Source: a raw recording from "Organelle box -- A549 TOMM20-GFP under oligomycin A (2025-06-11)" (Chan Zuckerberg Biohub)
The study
Live A549 human lung adenocarcinoma cells, endogenously GFP-tagged at TOMM20 (mitochondrial outer membrane), were given oligomycin A (0.5 or 5 µM), which blocks mitochondrial ATP synthase, or the vehicle DMSO, 3 h or 21 h before the first frame. Nine fields were filmed per condition.

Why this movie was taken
It is one field of well 04, an uninfected vehicle control given DMSO 3 h before the first frame, for comparison with the oligomycin wells. Top left: TOMM20-GFP. Top right: brightfield, one plane. Bottom left: nuclear stain. Bottom right: merge, GFP green and nuclear stain magenta. Spinning-disk confocal, 0.349 µm per pixel. There are only 3 frames, at 3, 4 and 5 h after treatment (the archive's general description mentions four time points), so cells can move, divide or detach unseen between frames. GFP is a maximum projection that may not span the whole cell depth. Contrast is fixed, gamma is 0.7, and the brightest parts can saturate. Bleaching, drift and focus are uncorrected. Fields of one well may overlap and are not independent replicates. The recording was not chosen for what it shows.

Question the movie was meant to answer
In vehicle-treated cells, do the mitochondrial network, the nuclei and cell shape or position change over these three hourly frames, and if so, how?

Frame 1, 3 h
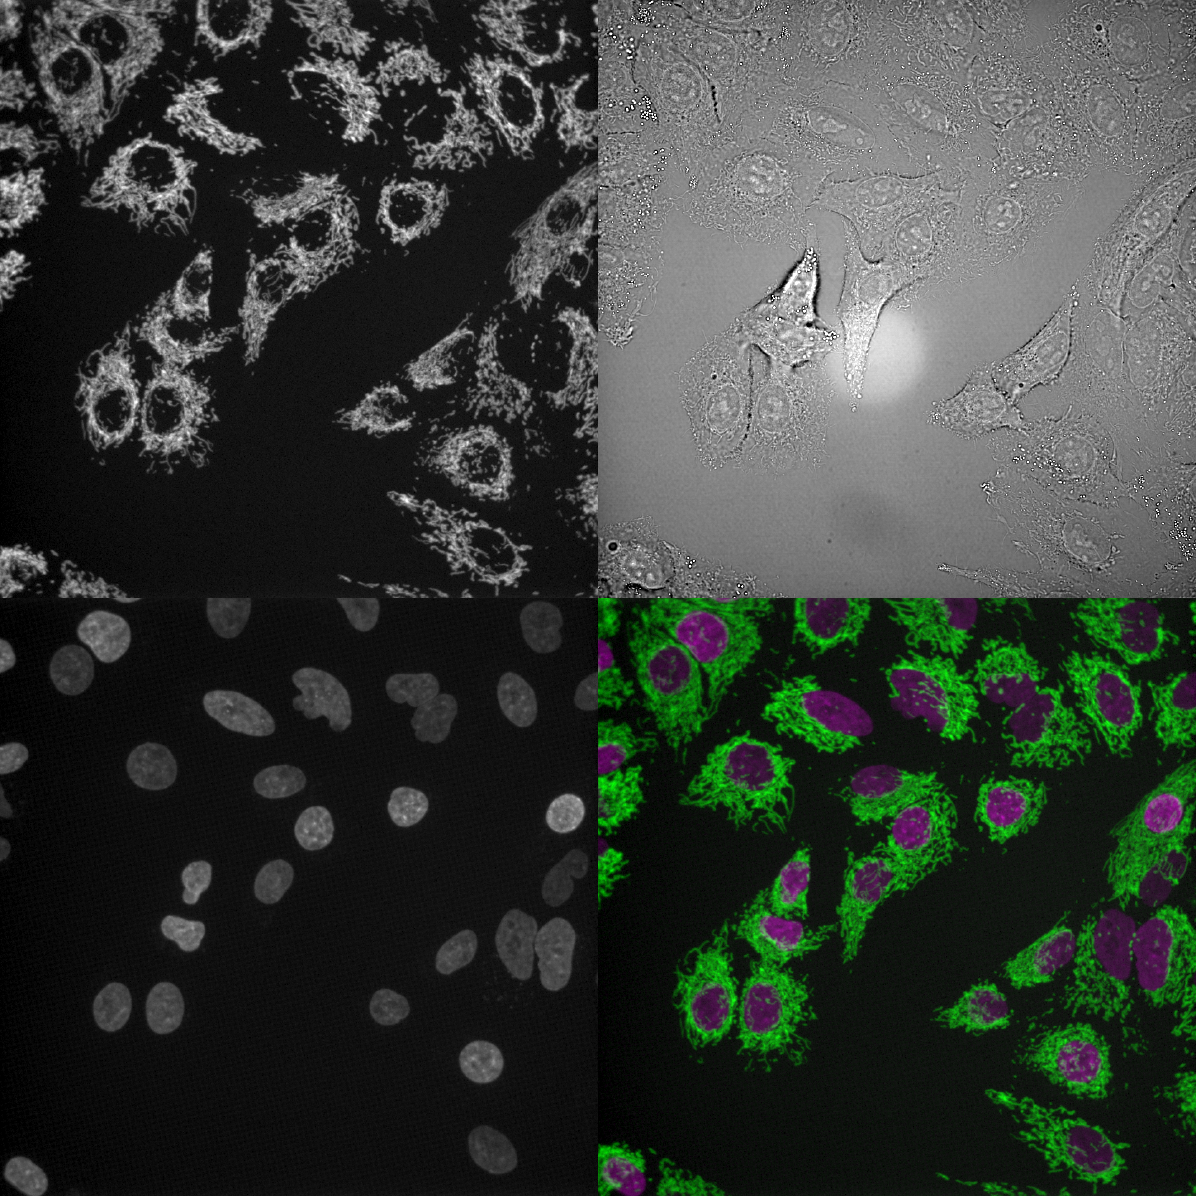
These A549 cells keep their mitochondria as a tubular network, outlined here by TOMM20, a receptor of the outer-membrane import complex. Fusion joins tubules, Drp1-driven fission cuts them, and microtubule motors spread them from around the nucleus. On the inner membrane, ATP synthase lets protons back into the matrix to make ATP; oligomycin blocks that step, and in other cells this can raise membrane potential and, under stress, promote fragmentation. These cells received only DMSO, so they show how much the network and cells vary without the block.

At 3 h the network looks healthy: most cells carry long, curved tubules that encircle the nucleus and fray into single threads toward the periphery, with no general breakdown into dots. Some cells instead gather their mitochondria on one side of the nucleus, probably reflecting cell polarity. The cells form a loose, subconfluent sheet, mostly flat and spread, with nucleoli visible. Nuclei are interphase, with no condensed mitotic chromosomes evident, though several are notched or lobed, a variation common in cancer lines. Two touching cells beside the open area are narrower and more refractile, with small, bright, indented nuclei; they may be recent daughters or partly retracted cells, which one frame cannot settle.

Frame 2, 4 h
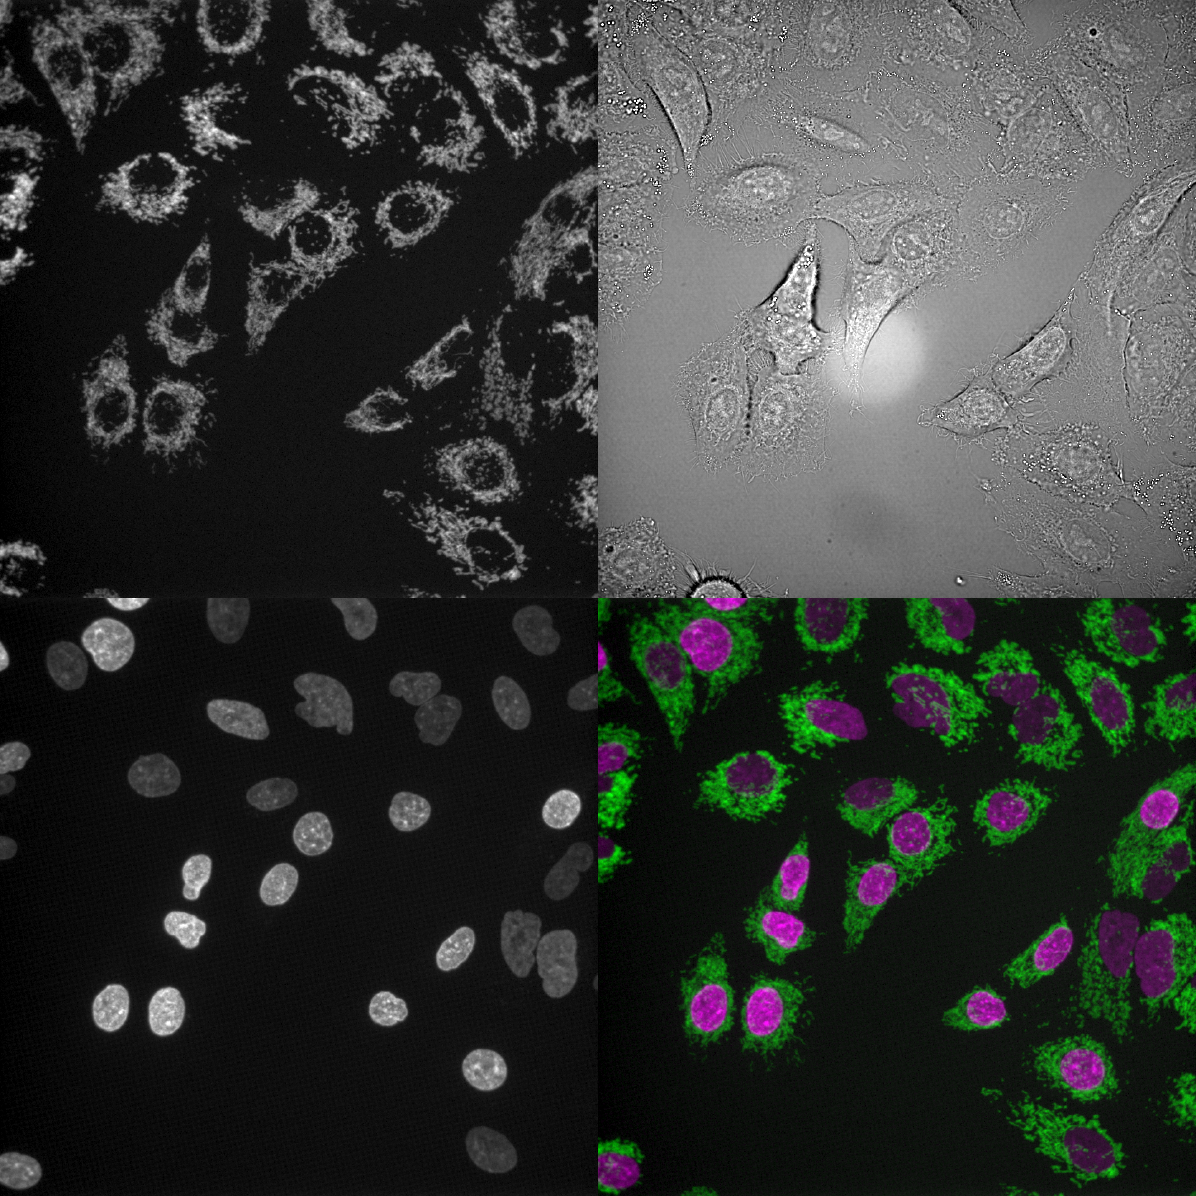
The mitochondria of many cells have shifted toward shorter elements, even without oligomycin. Where long threads reached the periphery at 3 h, TOMM20 now marks short rods and dots drawn closer to the nucleus, although a stretched cell at the field margin keeps long filaments. Fission probably now outpaces fusion, perhaps from light or handling stress. GFP is also dimmer, so bleaching or a focus shift could exaggerate the breaks, but the loss tends to be deeper in cells whose nuclei brighten, which uniform bleaching would not explain.

Eight nuclei, mostly in cells bordering the open area, stain about 1.7 to 3.4 times more brightly, while many others, including some of similar size, stay dim. Because nuclear area barely changes and total stain rises too, dye loading is likelier than chromatin condensation, with uptake, efflux or light dose probably differing between cells.

Nuclei move less than their own length, but a few cells begin to pull in: one narrows to a pointed tail, and the narrow pair draws back from a flat neighbour, leaving a row of fine fibres. The pair has not flattened, which somewhat weakens the recent-daughters idea. At the lower edge, a cell has rounded up on retraction fibres. An overlapping field of this well shows its chromatin, thread-like in a large round nucleus at 3 h and now a compact, ragged mass, so it has entered mitosis.

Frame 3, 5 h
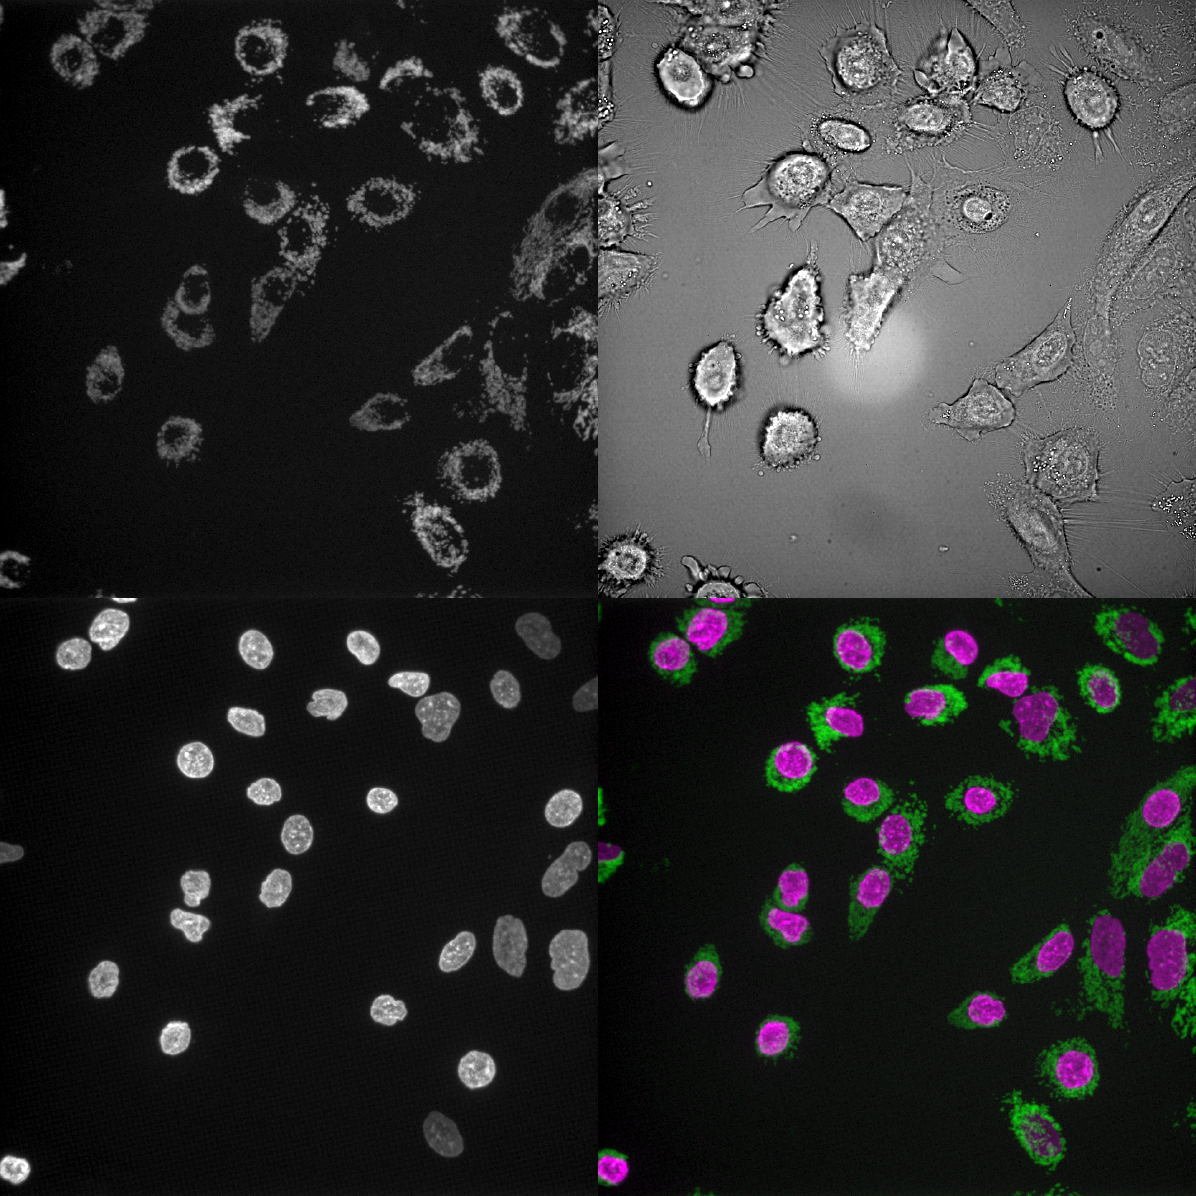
Most of these vehicle-treated cells, apart from a group toward the right margin, are now losing their spread shape: they retract, round up and leave fine retraction fibres where their edges had been, and the two flat neighbours below the narrow pair have pulled apart. Failing adhesions under actomyosin tension would produce this. Mitochondria collapse into tight perinuclear rings or caps with dimmer TOMM20. Crowding blurs fission in the rounded, thicker cells, but some flatter cells show separate round grains, so part of the fragmentation is probably real.

Many nuclei shrink in outline and brighten, apparently by two routes. In several upper cells that were dim at 4 h, total stain rises about threefold, so more dye is probably entering. In others, including a large lobed nucleus whose outline halves, total stain rises only slightly, so nuclei released from flattening, or chromatin compaction, concentrate it. One cell that stays fairly flat loses over a third of its nuclear area beside vacuole-like cytoplasm, so rounding is not required. None is clearly fragmented, so apoptosis is unproven.

The narrow pair has retracted further, favouring early retraction over recent division. The rounded cell at the lower edge now blebs; the overlapping field shows its chromatin still condensed and undivided, so mitosis has probably stalled or the cell is dying in it.

Several cells near the right margin stay spread, some keeping mitochondrial filaments, though one lower cell there draws back on long fibres. Without oligomycin, light-and-dye toxicity or culture stress is plausible, so similar changes in drug wells cannot automatically be credited to ATP synthase block.

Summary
A549 cells hold a flat shape by balancing substrate adhesion against actomyosin tension, while fusion, fission and microtubule transport shape and spread their mitochondria. At 3 h these vehicle cells were mostly spread, and TOMM20 outlined long tubules around the nucleus and out to the periphery. By 4 h many cells carried shorter, dimmer mitochondrial elements closer to the nucleus, although most cells were still spread; fission probably outpaced fusion, with bleaching or focus exaggerating the breaks. Eight nuclei, mostly beside the open area, also stained about 1.7 to 3.4 times more brightly without shrinking. A cell at the lower edge rounded up; an overlapping field shows that it had entered mitosis. By 5 h most cells in the left and centre had retracted, leaving fine fibres. Their mitochondria crowded into rings or caps, and many nuclei became smaller and brighter, while the mitotic cell blebbed and had not divided. Several cells near the right margin stayed spread, some with filaments. Failing adhesion under tension would explain the retraction. Its trigger is unknown; light-and-dye toxicity or culture stress is plausible.

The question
Yes, all three change, and the movie answers this partly. Between 3 and 4 h, long tubules give way to shorter elements and some nuclei brighten, while only a few cells begin to pull in. Between 4 and 5 h, most cells retract or round, mitochondria gather around nuclei, and many nuclei shrink in outline. Most nuclei move modestly, but the two flat neighbours below the narrow pair separate. Hourly frames cannot show fission, fusion or the path of movement, and dimming GFP and cell thickening limit the mitochondrial reading. The movie cannot identify the cause, or show that DMSO is responsible. Vehicle fields are not uniform: another field of this well, and one given DMSO 21 h earlier, stayed mostly spread over their three frames, while two overlapping fields of this well retracted in part.

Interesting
1. Mitochondria shorten at 4 h, before most cells retract at 5 h. Mitochondrial stress may precede adhesion loss rather than result from rounding. Confidence is moderate for the order and low for cause. Test: image every few minutes in z-stacks with a membrane-potential dye, with and without Drp1 depletion.

2. Nuclear brightening, compaction and retraction are separable. Two adjoining tapered cells at the right of the open area have bright nuclei at 4 h yet have not rounded at 5 h, while some dim nuclei at 4 h belong to cells that later retract. In the mitotic cell, chromatin area falls by more than half from 3 to 4 h with total stain unchanged; by 5 h its stain at least doubles with little further compaction. Dye loading and compaction may be distinct processes. Confidence is moderate. Test: compare the dye with tagged histone, measure nuclear volume, and block dye efflux.

3. Several cells near the right margin resist retraction, including some with large, fairly dim nuclei. Neighbour contact, lower dye load or less light could protect them; part of the retracting lower-left region lies in an overlapping field and may have been lit twice. Confidence is high for the difference here, low for its reason. Test: vary dye, light dose and density separately, image non-overlapping fields, include unimaged wells, and add death markers.

